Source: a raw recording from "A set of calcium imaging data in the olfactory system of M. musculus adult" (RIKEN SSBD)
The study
The authors use in vivo two-photon GCaMP imaging at several levels of the mouse olfactory system (sensory neuron cell bodies, their axon terminals in glomeruli, mitral/tufted cells) to compare activity during nasal airflow and during odors.

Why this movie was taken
It is one of repeated trials in field posterior2 of the olfactory bulb, in a series at airflow rates including 50, 100, 200 and 300, so that rates and trials can be compared. This is trial 3 at rate 100 (probably mL/min). GCaMP (variant not recorded; brighter when calcium rises) is imaged in mitral/tufted cell dendrites in glomeruli. Left: fluorescence, fixed contrast. Right: dF/F of the same field against the 0-9 s mean; black no change, red to yellow to white increase, blue to cyan decrease. Field 509 x 509 µm; 104 frames, 0.429 s apart, 0.0-44.2 s. Stimulus times are not recorded; an onset near 13 s is only inferred from sampled trials of the series, and the end is unknown. Frames are 3-frame running means, without motion or bleaching correction; single sniffs cannot be resolved and flicker or banding may be aliasing.

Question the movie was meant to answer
Does calcium in mitral/tufted dendrites change during nasal airflow at this rate, and if so where, when and in which direction?

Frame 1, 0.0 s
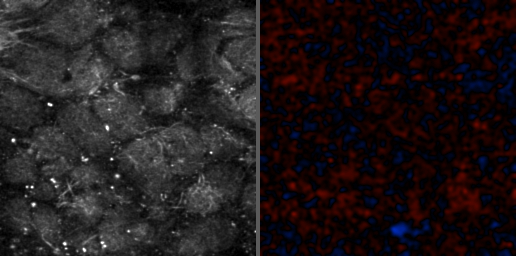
Mitral and tufted cells, the output neurons of the olfactory bulb, are near their resting state here. Their apical dendrites branch into tufts inside glomeruli, the rounded, textured territories packed across the field, about 50-100 µm wide and separated by darker borders. Fine bright processes running over and between some of them are probably dendrite branches; the compact bright dots could be autofluorescent granules or GCaMP aggregates.

From other work, sensory axons expressing one odorant receptor converge on each glomerulus and release glutamate onto these tufts, raising dendritic calcium, while periglomerular and short-axon cells inhibit both sides of the synapse. Many sensory neurons also respond to mechanical force, so airflow alone may drive or, through inhibition, suppress particular glomeruli. This trial tests that at one flow rate.

GCaMP now sits close to its own 0-9 s mean, with mostly weak, grainy deviations of both signs that do not follow glomerular outlines. Two patches do match glomeruli: a small one near the lower edge is below its mean, and the brightly tufted one above and beside it is slightly above. This probably reflects spontaneous or breathing-linked fluctuation, since the frame falls within the baseline itself and no airflow response can be inferred yet.

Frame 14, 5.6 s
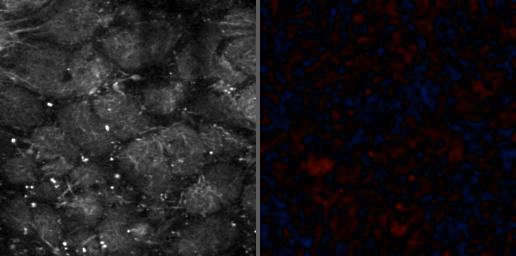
Before any inferred airflow onset, single glomeruli are already changing their calcium independently of one another. The clearest is the small glomerulus near the lower edge: its tuft stays below its mean through 2.6 s, is above it by 3.9 s and remains so now, and it also looks brighter in the raw fluorescence. Because this shift lasts, it is probably a real rise in the activity of its mitral/tufted dendrites, perhaps from spontaneous or breathing-driven input or from relief of inhibition, although slight tissue movement in depth could contribute.

Several glomeruli in the lower left instead alternate: a group is up at 0.9 s and down at 2.6 s, while its upper neighbour does the reverse before falling at 3.9 s; a small one between them is now slightly up. Their outlines suggest glomerulus-wide input, possibly aliased sniffing, but no trend. The brightly tufted glomerulus's early excess has faded, so it was transient. A later airflow response must exceed this baseline variability.

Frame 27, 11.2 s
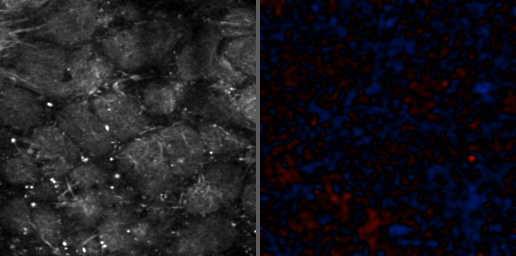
Glomeruli are still fluctuating separately, and the strongest activity so far comes before the inferred airflow onset. In the lower left, the mitral/tufted tuft of one glomerulus is clearly above its mean at 9.4 and 10.3 s, then largely fades by now, while the neighbour below and beside it rises by 10.3 s and stays weakly up. The glomerulus above it was low at 8.6-9.4 s and is now near baseline. Such opposite changes could reflect separate sensory input or inhibition between glomeruli, though aliased breathing could also produce them.

The small glomerulus near the lower edge stays high through 7.3 s, but is below its mean from 8.6 s to now, and its tuft dims in the raw fluorescence. Its earlier rise was therefore a seconds-long fluctuation rather than a lasting increase. Neighbours moving oppositely argue against a uniform depth shift, but not local tissue movement. The brightly tufted glomerulus, slightly up at 6.4 s, is now mildly low. None of this can yet be assigned to airflow.

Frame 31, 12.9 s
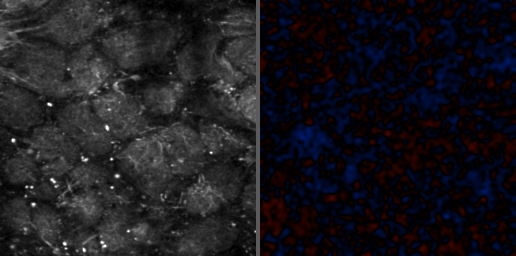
The tufts remain in the fluctuating state of the baseline, and no shared response has appeared just before the inferred airflow onset. The small glomerulus near the lower edge stays low until 12.0 s, weakens its deficit at 12.4 s and is near its mean by now, so its mitral/tufted calcium is recovering after a dip of about 4 s. The lower-left neighbours that were up at 11.2 s lose most of their excess by 12.0 s, while the corner glomerulus becomes weakly elevated and stays so.

Two other tufts move downward. The small, compact glomerulus above the large central pair goes from slightly high through 12.0 s to slightly low now, and one at the left falls below its mean. Less sensory drive or more periglomerular inhibition could do this, as could aliased breathing or tissue movement. The large central glomeruli are only faintly and patchily raised. These changes are small and opposite in sign, so they resemble ongoing variability more than an airflow response.

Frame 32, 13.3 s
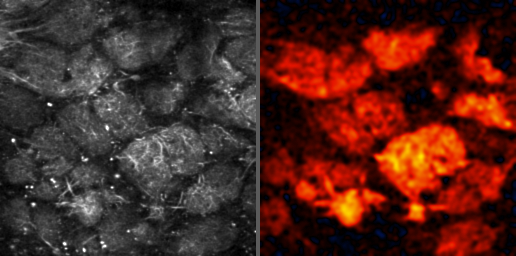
Many glomeruli are now strongly activated together, with calcium rising in their mitral/tufted tufts within one frame step. This far exceeds the earlier fluctuations and coincides with the inferred airflow onset, so it is probably the response to flow. The large central pair and a spiky tuft at the lower left rise most, with dendrites standing out in the raw fluorescence, while upper, left and right-hand glomeruli and the brightly tufted one rise less.

The small compact glomerulus above the central pair and the small one near the lower edge stay near baseline, as do most gaps between glomeruli, which argues against a field-wide brightness or depth change. Thin processes and a compact spot below the central pair also rise, perhaps dendrites and a tufted cell body.

Synchronous sensory input, possibly mechanical, could drive this, with its strength varying by glomerulus; trace odor or a sniffing change remains possible. Frame averaging hides the order of onset, and no clear suppression appears yet.

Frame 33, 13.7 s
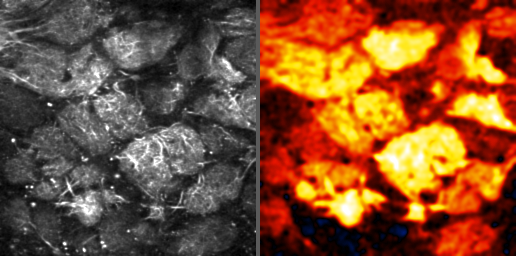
The airflow-timed response is still building: mitral/tufted dendrites gain much more calcium in this one step, and more glomeruli join. The large central pair, the spiky lower-left tuft, the upper glomerulus and those at the right are now strongest, with tufts brightening in the raw fluorescence. The left pair and the two below it catch up, and glomeruli along the top edge, near baseline before, are now clearly raised. The later glomeruli may receive weaker or slower input, though the three-frame average spreads a sharp onset over about a second, so part of this climb is smoothing.

The response remains selective. The dim glomerulus at the left edge and the compact one above the central pair change little, while the small one near the lower edge and patches beside it fall slightly below their means. Lateral inhibition could cause that dip, but it is no larger than baseline swings. Faint rises in the gaps are probably out-of-focus dendrites or scattered light.

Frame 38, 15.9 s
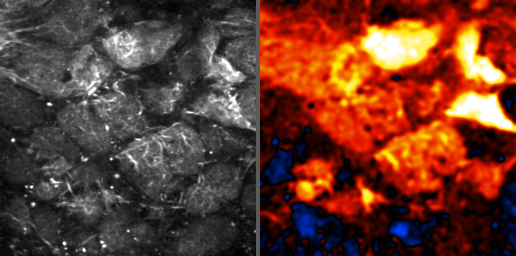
The response peaks at about 14.2-14.6 s and then splits by glomerulus: most mitral/tufted tufts lose calcium, while a few hold it. The spiky lower-left tuft and the large central pair are among the first to fall, whereas the upper-left glomeruli peak about one step later. By now all are only moderately raised and their dendrites have dimmed in the raw fluorescence. The upper glomerulus and two at the right remain strongly active, although display saturation hides their exact peaks.

The decline could reflect receptor adaptation, synaptic depression or growing periglomerular inhibition. Flow may also have stopped, but persistent tufts would then need slower input or recurrent excitation. Slow GCaMP decay probably smooths the fall but does not easily explain such different durations.

The small glomerulus near the lower edge and another at the lower left stay below their means throughout, and a left-edge one drops below after its weak rise. This persistence strengthens the case for suppression, probably lateral inhibition, although baseline drift or movement remains possible.

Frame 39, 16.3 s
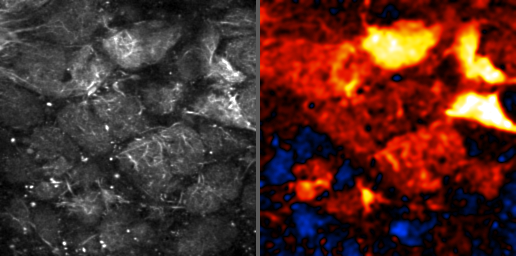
The response is now decaying in nearly every glomerulus, but the ranking between them holds. Mitral/tufted calcium in the left pair, the large central pair and the ones between drops by a visible step, leaving weak elevation. The upper glomerulus, saturated on the display until now, also falls, so its activity was prolonged rather than sustained indefinitely. At the right, the upper glomerulus declines modestly while the wedge-shaped one below it is still saturated, which could hide a fall. A continuous decline of this kind fits fading drive, by adaptation or the end of flow, filtered through GCaMP's slow decay; longer-lasting input or recurrent excitation may prolong the strongest tufts.

The zone below baseline is spreading at the lower left, where a tuft near its mean a step ago joins its left-edge neighbour, and the small glomerulus near the lower edge stays low. That one and the left-edge neighbour are now about 21% and 11% below their means, nearly twice and more than twice their deepest baseline dips, and both also fall at this time in the other three trials at this rate. They are therefore probably suppressed by the stimulus, as outlasting periglomerular inhibition exposed by fading excitation would do; the newly joined tuft is only about 4% low and remains uncertain.

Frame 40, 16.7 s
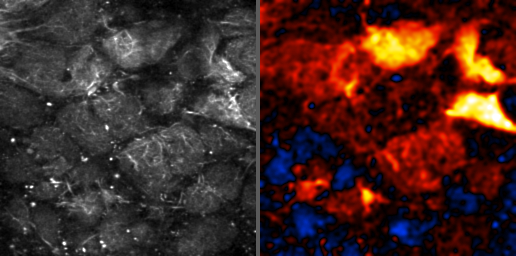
Calcium keeps draining from the mitral/tufted tufts, and the slowest glomeruli have now joined the decline. The wedge-shaped one at the right, previously saturated, loses part of its saturated area and its edges weaken, so its activity is also prolonged rather than steady. The upper glomerulus and the one above the wedge fall another step. The two glomeruli below the left pair are almost back to their means, while the large central pair stays weakly raised. Fading drive filtered through GCaMP's slow decay would explain this, whether from adaptation or the end of flow.

Within the left pair and the central pair, a few thick processes stay above the surrounding tuft, probably dendrite branches that started from a higher peak or clear calcium more slowly.

Shallow deficits deepen or widen at the lower left, and the brightly tufted glomerulus, about 65% above its mean at 14.2 s, has fallen about 6% below it. A tuft that was clearly excited and then undershoots fits inhibition outlasting excitation. Bleaching is an unlikely cause, because the deficits are confined to certain glomeruli while silent parts of the field stay at baseline.

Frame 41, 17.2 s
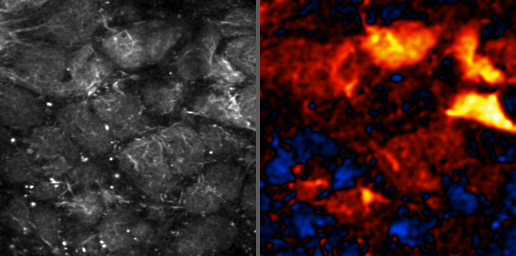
The mitral/tufted tufts are still losing calcium, and the slow glomeruli now carry most of the remaining response. The upper glomerulus drops by another clear step, unevenly: its strongest signal shrinks to a spot and an oblique strip in the brightly meshed tuft on its left, while the rest becomes more moderate. Those dendrites may have peaked higher or still receive input, or the outline may enclose two glomeruli with different decay. The wedge-shaped one at the right loses nearly all its saturated area but remains strongest. The central pair fades further except along a thick process at its edge, while the spiky lower-left tuft largely holds. Such unequal decay suggests that input or inhibition differs between glomeruli, beyond GCaMP's own kinetics.

The deficits are not deepening uniformly: two at the lower left become patchier, while the brightly tufted glomerulus reaches about 9% and the small lower-edge one about 19% below their means. Both are beyond their baseline dips, and both fall again at this time in the other trials at this rate, so suppression by the stimulus is now the better reading, although its source cannot be seen. The compact glomerulus above the central pair shows only speckled dips.

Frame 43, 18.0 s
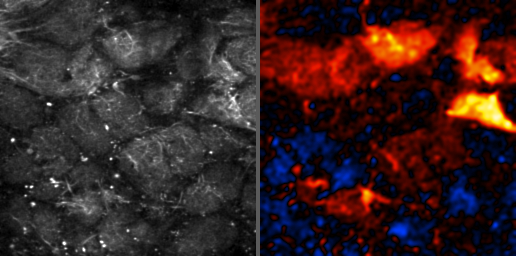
The responding glomeruli are leaving the fast decay and settling into a slower, sustained phase. In the wedge-shaped and upper glomeruli, mitral/tufted calcium falls only slightly over this interval, to about 85% and 50% above their means, so their decline has slowed and they remain the strongest. In the left pair the fall has stopped: the larger, left-hand glomerulus regains a little, from about 15% to 19%, and fills in more evenly, while its partner stays near 18%. A fall that halts in several glomeruli at once suggests that a weaker, continuing sensory drive remains after the adapting part has gone, which would fit flow that is still on. The thick process at the pair's lower edge fades steadily, and the tissue has moved sideways by just under a micrometre since onset, so single processes are poorer evidence than whole tufts.

The large central pair approaches baseline except for its edge process.

Around them, the lower-left deficits spread and begin to join. Their glomerulus-like outlines fit persistent inhibition better than a field-wide loss of signal. The shallow dip below the wedge-shaped glomerulus is only baseline-sized.

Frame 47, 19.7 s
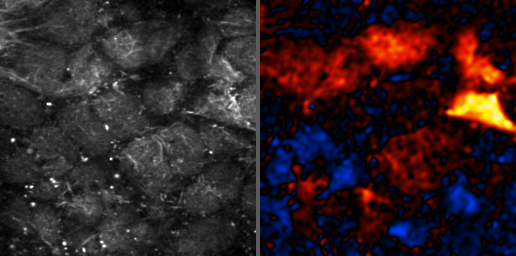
The glomeruli are settling into separate states: one holds its calcium while most other responders drift down. In the wedge-shaped glomerulus at the right, the mitral/tufted tuft stays between about 84% and 92% above its mean, so its earlier decline has stopped. A plateau of more than 1.5 s is hard to get from GCaMP decay alone, which suggests continuing sensory input or recurrent excitation and would fit flow that is still on.

The left pair slips from about 18.9 s, to roughly 13% above its mean. The upper glomerulus loses most of its brightest spots by now, and the spiky lower-left tuft dims except for a few processes. The large central pair fills in weakly from 18.5 to 18.9 s, then slips slightly, a change of only a few percent.

The deficits at the lower left, in the brightly tufted glomerulus and at the lower edge persist with glomerulus-like outlines, about 10-20% below their means. The same glomeruli are low at this time in the other three trials at this rate, which supports suppression by the stimulus, probably sustained inhibition or a loss of tonic sensory drive. The small lower-left tuft has meanwhile left its deficit and is slightly above its mean.

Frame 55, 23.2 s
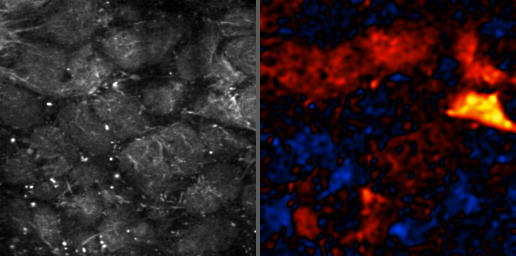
The glomeruli still responding rise and fall together within their sustained phase, about 10 s after the inferred onset. In the wedge-shaped glomerulus, mitral/tufted calcium dips from about 88% to 68% above its mean by 20.6-21.0 s, regains 85% at 21.9 s and then eases to about 66% by now. The upper glomerulus follows the same course, 36% to 29%, back to 43%, then 22%, with a weaker echo in the right-hand member of the left pair. Decaying GCaMP cannot produce a shared regain, so these tufts probably follow a common change in sensory drive. The upper glomerulus also regains calcium at about 21-21.5 s in the other trials at this rate, so the wave may be tied to flow delivery or circuit dynamics rather than to random sniffs, though aliasing is possible. The large central pair returns almost to its mean.

At the lower left, one small tuft beside the still-depressed corner glomerulus climbs slowly from about 5% above its mean near 20 s to 16% by now, having started this response below it, so its suppression is giving way to excitation while flow probably continues. Deficits at the lower left and in the brightly tufted glomerulus become shallower, which fits waning inhibition and not bleaching.

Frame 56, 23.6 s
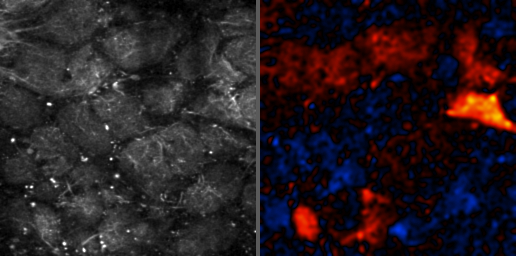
The wedge-shaped glomerulus at the right is now coming off its sustained phase. Its mitral/tufted calcium falls by a clear step across the whole tuft, from about 66% to 48% above its mean, after smaller losses since 22.3 s, while its outline and internal hot spots keep their positions. That pattern fits weakening sensory input or recurrent excitation better than tissue movement. Flow may be ending, but one step cannot separate that from adaptation or a passing fluctuation, and the tuft remains the most active.

The small lower-left tuft beside the depressed corner glomerulus moves the opposite way in the same step, doubling its rise from about 16% to 32% and filling in evenly. Its slow climb has turned steep just as the wedge falls, and this pairing occurs at the same time in the other three trials at this rate. One event probably drives both, such as flow stopping and releasing this tuft from inhibition; it also argues against a field-wide loss of signal.

The upper glomerulus fades slightly and the central pair is almost at its mean. Shallow deficits become a little more continuous in the glomeruli left of the central pair and in one between the upper and right-hand responders, but amount to only a few percent.

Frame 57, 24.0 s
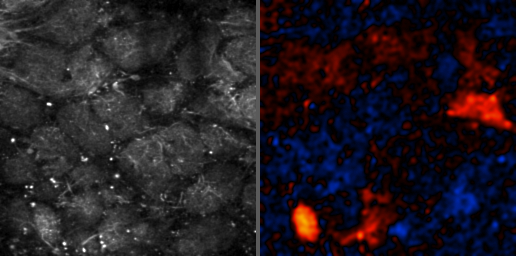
The wedge-shaped glomerulus keeps losing mitral/tufted calcium, and the small lower-left tuft has overtaken it as the most active. The wedge falls by a second clear step across its whole tuft, with its hot spots fading in place, so a one-frame fluctuation is now unlikely. Loss of sensory input or recurrent excitation, followed by GCaMP's slow decay, would give this fall, though the three-frame average may spread one abrupt drop over both steps. The upper glomerulus, the left pair and the one above the wedge weaken too, which fits a shared loss of drive, perhaps flow ending.

The small tuft instead climbs to about 55% above its mean and brightens in the raw fluorescence, rising in step with the wedge's fall. Since the other three trials at this rate show the same crossing at the same time, it is probably an off-response, by release from inhibition or delayed input, rather than spontaneous activity. The corner glomerulus beside it moves closer to its mean, giving no sign that the rising tuft suppresses it. The shallow deficit between the upper and right-hand responders reaches about 7%, slightly beyond its baseline dips.

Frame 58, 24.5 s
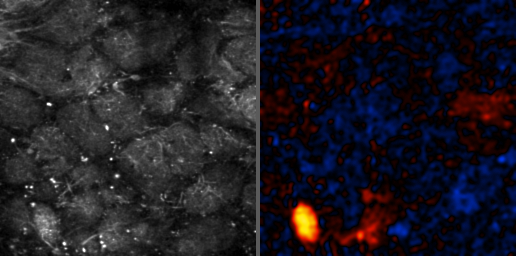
The wedge-shaped glomerulus has now lost most of its mitral/tufted calcium, and the other long-lasting responders fall with it. Its hot spots nearly vanish, leaving a weak, patchy rise about 1.3 s after the steep fall began. The glomerulus above it and the upper one are almost at their means, and the left pair keeps only faint traces. A shared, fast fall after some 10 s of activity fits withdrawal of sensory drive better than slow adaptation. The fall comes at the same time in the other trials at this rate and in one trial at rate 300, so flow probably ended near 23 s.

The small lower-left tuft still climbs, to about 80% above its mean, and brightens in the raw fluorescence. Its steep rise began in the same step as the wedge's fall and repeats in those trials, so it is probably an off-response: mitral/tufted dendrites firing as the stimulus, or inhibition driven by it, is withdrawn. In other work with odors, a small share of responding glomeruli, about 2%, and some juxtaglomerular cells responded at offset (PMC3578271). The tuft beside the low lower-edge glomerulus barely changes. The brightly tufted and small lower-edge glomeruli stay below their means, so not every suppressed tuft rebounds at once.

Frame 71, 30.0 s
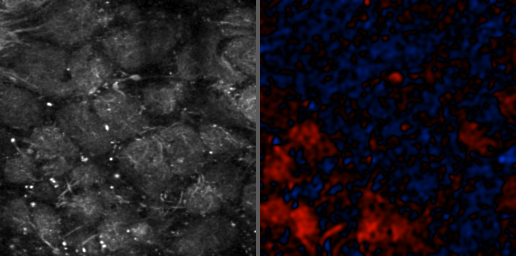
Glomeruli that were suppressed or only briefly excited during the inferred flow are now becoming active in turn, while the small lower-left tuft recovers. That tuft peaks at about 24.9 s, roughly 87% above its mean, then steadily loses mitral/tufted calcium and dims in the raw fluorescence, so its off-response is a long transient.

A tuft at the right edge, which gave only a brief onset response, brightens from about 24.9 s, peaks near 26-27 s at almost 50% and is nearly gone now. The left-edge and corner glomeruli, excited at onset and then low, rise from about 25 s and stay raised by 13-18%, followed by the small lower-edge one by 27.5 s. The brightly tufted glomerulus's deficit also briefly reverses. Several suppressed tufts thus overshoot after flow probably ended. The same glomeruli do so in the other three trials at this rate, whereas fluctuations before flow do not match between trials, so this is a response to flow and its end. Lifting of periglomerular inhibition or rebound excitability could cause it; the staggered timing suggests that each glomerulus is released at its own pace.

A compact spot on a process below the upper glomerulus, previously below its mean, also rises to about 20%, probably a juxtaglomerular or tufted cell body.

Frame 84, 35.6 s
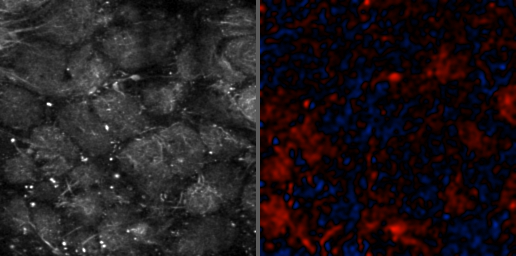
The tufts that became active after flow probably ended are now in slow, uneven after-activity rather than a single rebound. The small lower-left tuft continues to lose mitral/tufted calcium and is nearly at its mean by 33.9 s, while the corner, left-edge and small lower-edge glomeruli remain raised for several seconds, the last two only slowly weakening or fluctuating. The tuft at the right edge rises again from 31.8 s, and a glomerulus to the right of the upper one joins by 32.6 s and stays up. The brightly tufted glomerulus, previously suppressed, becomes weakly raised by 33.9 s.

Most of these tufts are also weakly raised at this stage in the other trials at this rate, so a long aftermath of the stimulus is likely, perhaps a slow rebound or a lasting change in sensory drive or inhibition. Their second-by-second ups and downs are less consistent and may be spontaneous or breathing-driven. The spot on the process below the upper glomerulus stays raised, suggesting persistent activity in that cell. A glomerulus above the central pair dips shallowly, deepest near 33.9 s, within baseline variability. Paired rises and falls beside a bright granule reflect a sideways tissue shift of just under a micrometre, present since the flow period, so thin processes are poor evidence.

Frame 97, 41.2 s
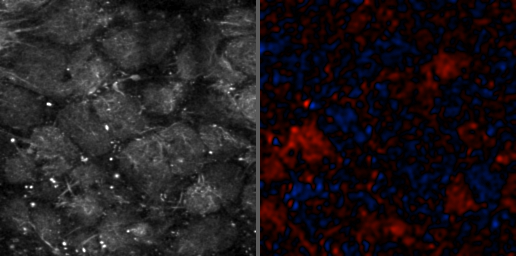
The glomeruli remain in late, uneven activity, with mitral/tufted tufts rising and falling over a few seconds rather than settling at baseline. The textured glomerulus beside the left-edge one rises clearly by 36.5 s, weakens through 38.6 s, then rises again by 40.3 s and holds. The glomerulus to the right of the upper one and the brightly tufted one also weaken around 38.6-39.5 s and recover, so these separated tufts may share breathing-linked drive or a change in brain state. However, a shallow drop spreads over much of the upper field and the central pair at the same time, so a small depth shift or brightness drift could contribute.

Other tufts differ: the right-edge one loses most of its calcium and the corner one weakens unevenly. Near the lower edge, the small glomerulus falls below its mean from 37.3 s and is back above it by about 40.3 s, while its neighbour fades more slowly. The spot on the process below the upper glomerulus, about 25% up at 36.5 s, has weakened to less than half of that.

The textured, brightly tufted and right-of-upper glomeruli were suppressed late in flow and are weakly raised in this period in most other trials at this rate, so their raised level is probably a slow after-effect. The second-long swings do not match between trials and look like ongoing input.

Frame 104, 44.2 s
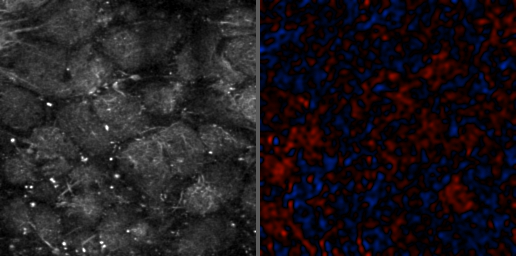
The late activity is subsiding across several separated glomeruli, though a few mitral/tufted tufts remain weakly raised as the recording ends. The brightly tufted glomerulus gains calcium until about 42.1-42.9 s, then drops. The textured glomerulus beside the left-edge one holds until 42.9 s, and the one right of the upper glomerulus weakens from then; both are patchy by now. The small lower-edge tuft fades by 43.8 s, while the left-edge glomerulus stays up. This near-common decline fits a shared loss of breathing-linked drive or a brain-state change. A depth shift explains it less well, because the shallow deficits over the upper field and left of the central pair weaken meanwhile and the central pair is faintly raised.

Overall, this trial shows a strong, selective calcium rise at the inferred onset, peaking within about 1.5 s and continuing at a lower level for some 10 s in the wedge-shaped, upper, above-wedge and left-pair glomeruli. Other glomeruli are suppressed during that time and overshoot afterwards. These dips and late rises fall in the same glomeruli at similar times in the other three trials at this rate, so they belong to the response, although the inhibition behind them is inferred.

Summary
Sensory axons carry each receptor's input to its own glomerulus, where mitral and tufted dendrites receive it and local interneurons can shape it. Before 13 s, single glomeruli rose and fell independently over seconds. At 13.3 s, many tufts gained calcium within one frame step. The response strengthened at 13.7 s and peaked at about 14.2-14.6 s where the display is not saturated, while some neighbours changed little or dipped.

Durations then diverged. The large central pair was only weakly raised by 18.0 s. The wedge-shaped glomerulus at the right held about 65-90% above its mean until about 23 s, with a dip and regain near 21-22 s shared by the upper glomerulus. The upper glomerulus, the one above the wedge and, weakly, the left pair also stayed raised until then. Several others, including the brightly tufted one, fell 10-20% below their means. Near 23.5 s the sustained tufts fell together while a small lower-left tuft, slowly climbing since about 19 s, rose steeply, peaking at about 24.9 s and recovering by about 34 s. Previously suppressed or briefly excited tufts then overshot, and only weak activity remained at 44.2 s.

Smoothly fading sensory drive and slow GCaMP decay cannot explain all these time courses, so input or inhibition probably differs between glomeruli.

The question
Largely yes. Mitral/tufted calcium clearly rises at the inferred onset, in many but not all glomeruli, most strongly in the central pair, spiky lower-left tuft, upper glomerulus and right-hand ones (13.3-14.6 s; shown at 13.7 s). By 18.0 s the response is concentrated in the upper and right-hand glomeruli, which fall together near 23.5 s, so flow probably lasted about 10 s.

Decreases are shallow but real (18.0 and 24.0 s). Individual baseline dips, such as the small lower-edge tuft at 0.0 s, do not repeat between trials, but the dips during flow fall in the same glomeruli in the other three trials at this rate and mostly exceed the baseline range. Inhibition as their cause is inferred. In other work, airflow drove sensory axons in about half of glomeruli (PMC13116878). Without stimulus times, a no-flow trial or a breathing record, the rise cannot be firmly assigned to flow itself rather than trace odor or altered sniffing. This movie cannot show rate dependence; in single comparison trials, the sustained phase was nearly absent at rate 50 and stronger in several glomeruli at rate 300.

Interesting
1. Response duration differs between glomeruli: the central pair is mostly transient, the wedge and upper glomeruli sustained, in all four trials at this rate. This could reflect different receptor adaptation or local circuits. I am confident of the difference, but not of its cause. Test: vary flow duration and image sensory axon terminals in the same glomeruli.

2. The brightly tufted glomerulus is excited at 13.7 s, then about 10% below its mean at 18.0 and 24.0 s, and weakly raised late. This sequence repeats at this rate, but in one trial at rate 300 it stayed raised through most of the flow period. Confidence is high for the sequence and low for delayed inhibition as its cause. Test: motion-corrected repeats with local GABA receptor blockade.

3. The small lower-left tuft is near its mean at 13.7 s, suppressed by about 15% at 15.9 s, and the most active at 24.0 s. Its steep rise starts in the same step as the wedge's fall and peaks at 24.9-25.3 s in all four trials, so it is probably an off-response; off-responses are known in mitral cells but were not detected in external tufted cells (PMC4219419). Its earlier slow climb suggests that inhibition was already waning. Confidence is high for the timing and low for the mechanism. Test: see whether the peak follows flow offset when duration is changed.

